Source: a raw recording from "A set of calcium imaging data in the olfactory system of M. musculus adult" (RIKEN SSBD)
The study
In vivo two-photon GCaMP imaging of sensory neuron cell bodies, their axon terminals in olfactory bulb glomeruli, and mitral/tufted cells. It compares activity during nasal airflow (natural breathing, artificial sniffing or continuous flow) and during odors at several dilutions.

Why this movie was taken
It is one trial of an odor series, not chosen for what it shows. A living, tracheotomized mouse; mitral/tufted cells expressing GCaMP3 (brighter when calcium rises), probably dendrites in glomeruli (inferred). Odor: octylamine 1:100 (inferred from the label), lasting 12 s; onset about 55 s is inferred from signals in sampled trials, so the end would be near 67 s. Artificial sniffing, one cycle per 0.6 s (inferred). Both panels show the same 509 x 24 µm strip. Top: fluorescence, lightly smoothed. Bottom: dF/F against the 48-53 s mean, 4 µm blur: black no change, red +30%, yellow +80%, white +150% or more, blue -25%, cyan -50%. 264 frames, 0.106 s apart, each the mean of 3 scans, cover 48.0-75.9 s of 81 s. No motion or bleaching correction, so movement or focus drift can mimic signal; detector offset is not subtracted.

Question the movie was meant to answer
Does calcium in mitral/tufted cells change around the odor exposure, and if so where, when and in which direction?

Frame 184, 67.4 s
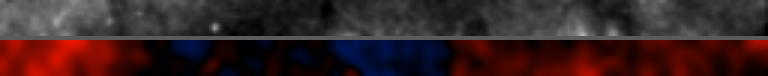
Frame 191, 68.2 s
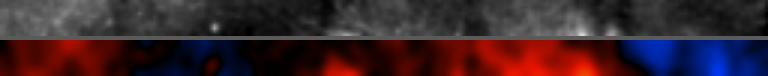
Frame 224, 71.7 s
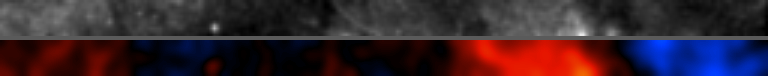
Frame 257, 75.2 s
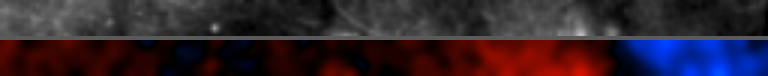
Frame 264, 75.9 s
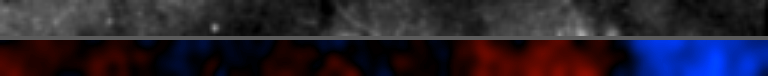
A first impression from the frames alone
One glomerulus loses its airflow pulses after odor and stays silent for at least 8 s while its neighbours still pulse. Seen: the tufts pulse by about 13% before odor and 20-25% under odor. The peak due near 67.6 s never comes. The whole patch then lies flat at -17 to -20% within a sharp border until the end, while the adjacent patch keeps its sniff-period pulses. Simple odor removal should restore the airflow pulses. Per the notes, sampled sister trials repeat the silence and start with pulses intact, so it is reversible. Inference: sensory neurons here stop responding to airflow (desensitization, block or hyperpolarization), their terminals release less, or the tufts are held inhibited. A long loss of the mechanical response after strong odor would mean both stimuli share a step that can be exhausted, plausibly in the cilia.

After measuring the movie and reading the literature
Smell-map unit stops following air after odor
In 4 of 4 trials from one imaging field, one odor-activated unit of the mouse olfactory bulb stopped its rhythmic response to airflow for at least 8 seconds after a strong odor, while a neighbouring unit kept a weakened, later re-timed rhythm; the cause is untested.

What is missing comes first. There is no blank valve trial, flow record, sensory-axon imaging or second field, so the cause cannot be told. The claim below concerns one glomerular territory in four trials.

The olfactory bulb follows nasal airflow even without odor. The strip-end patch (E) pulsed by 12-13% with each artificial sniff before octylamine, and by 19-24% at 60-66.5 s. In 4 of 4 trials, after a last peak at 66.9-67.2 s, its fluorescence decayed with a time constant of 0.44-0.62 s to a flat floor below baseline. The rhythm left was 5-7% of its former size, about background, until the excerpt ended. The gray panel gives 3-4%, and small tiles exclude cancelling phases. A residue below about 10% would have been missed. Every trial began with normal pulses, so the loss is reversible if the trials were consecutive.

Movement, repeated frames and frame averaging do not explain it. Nor did the pump stop: a small sniff-frequency rhythm appeared in the curved-dendrite patch (C), and the adjacent patch (D) kept one, in 4 of 4 trials. A change in flow strength at the valve remains possible.

The reader's contrast with normal neighbours is too strong. D fell to 31-49% of its pre-odor rhythm, nearly faded at 71-73 s, then came back 113-140 degrees later in the cycle.

The floor below baseline fits a simple stop of the drive: the pre-odor mean included calcium left by successive pulses, and a filter model brackets the observed fall (inference).

Evidence on the site is mixed. Both patches with a strong airflow rhythm weakened, and E's modulation declined during odor from 0.27-0.28 to 0.17-0.18, which suits adaptation. But it was still above its pre-odor size at the end of odor, and unchanged relative to mean fluorescence, which speaks against plain exhaustion. The most strongly activated patch (A) kept its weak rhythm, which speaks against a general rule. Sensory adaptation, bulbar inhibition and afterhyperpolarization all remain open. The pre-odor rhythm itself might reflect trace odor rather than mechanical drive.

Post-odor suppression of odor-activated mitral/tufted glomeruli is published (PMC13066794). What I did not find is its sniff-by-sniff form under controlled airflow. The likely source, Iwata et al. 2017, could not be read and may plot it. I rate this a robust observation, a new case of a known after-effect, with an untested mechanism.

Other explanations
1. Airflow changed at the valve switch. A full stop is about 2%: the 1.67 Hz signal in C and D persists. A change in flow rate or pressure contributing is about 12%: D's amplitude and phase change and C's new rhythm would fit it, and a blank trial is missing.
2. Focus drift or motion, about 1%. Against: spots and landmarks <=0.3 px, E structure correlation 0.74-0.85, indicator-like decay, 4 of 4. No axial scan exists.
3. Bleaching or saturation, about 1%. Against: abrupt, one patch, normal pulses in the next trial.
4. Residual odor holding a plateau, about 1%. Against: fluorescence falls below baseline.
5. Lateral inhibition from glomeruli activated at offset, about 15%. For: C rises at 67.7-68.0 s. Against: E starts falling after 66.9-67.2 s, earlier; unseen glomeruli could do it.
6. Depolarization block of sensory neurons, about 5%. Seen in OMP-null neurons; heterozygotes at rest were not silenced. Genotype here unknown.
7. E's pre-odor rhythm was driven by trace odor in the air line, so ordinary odor adaptation suffices, about 15%. Not excluded; it would remove the 'mechanical' meaning.
Rivals 5-7 are mechanisms within 'real suppression' and overlap.

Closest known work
Nearest: PMC13066794 (opened; iScience 2026). GCaMP6f in M/T glomerular dendrites, awake mice, 5 s odors. Same: glomeruli active during odor are suppressed after it, others turn on, for seconds or longer. Differs: in the passages read, sniff cycles are not resolved, airflow is not controlled and the airflow response is not isolated. Left as possibly new here: sniff-by-sniff loss in one glomerulus, and re-timing in a neighbour, under artificial sniffing.
PMC4585128 (opened): 30 s odor weakens later odor responses of the same glomeruli for minutes (70% at 1 min), attributed to sensory adaptation. Differs: tested with odor, not air; partial.
PMC7198493 (opened): mechanical firing needs cAMP production; OMP-null neurons are silenced by repeated puffs or odor. Differs: mostly slices and mutants.
PMC13116878 (opened): basal glomerular activity partly airflow-driven. Differs: ratio imaging over minutes.
PMC7378796 (opened): baseline sniff-locking; passages read do not address post-odor loss.
PMC4672005 (opened) and PMC7335155 (opened): no relevant passage found.
Not readable: PMC3761593, odor afterimage, and PMC4299258, receptors and mechanosensitivity.

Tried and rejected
Rejected: motion or focus; repeated frames; pump stop; colour decoding as the source, since the gray panel shows the same loss; cancellation of opposite phases inside E (tiles).
Corrected: 'neighbours still pulse' is only partly true (D at 31-49%). My earlier statement that E's modulation was largest until the last odor sniff was wrong; it declined from 57.6-61 s onward.
Active hyperpolarization is not needed for the dip.
An unfiltered registration of E gave 2.1-2.5 px; spots did not move and the high-pass shift is <=0.8 px, so I attribute it to the intensity change, though a small local shift of E is not excluded.
Processing: three scans are averaged into 0.106 s frames, about 5.7 per sniff cycle, identically before and after odor, so averaging cannot remove the rhythm only afterwards. The excerpt hides 76-81 s and so any recovery there. The 509 x 24 um strip and dF/F normalization without offset subtraction affect sizes, not the loss.

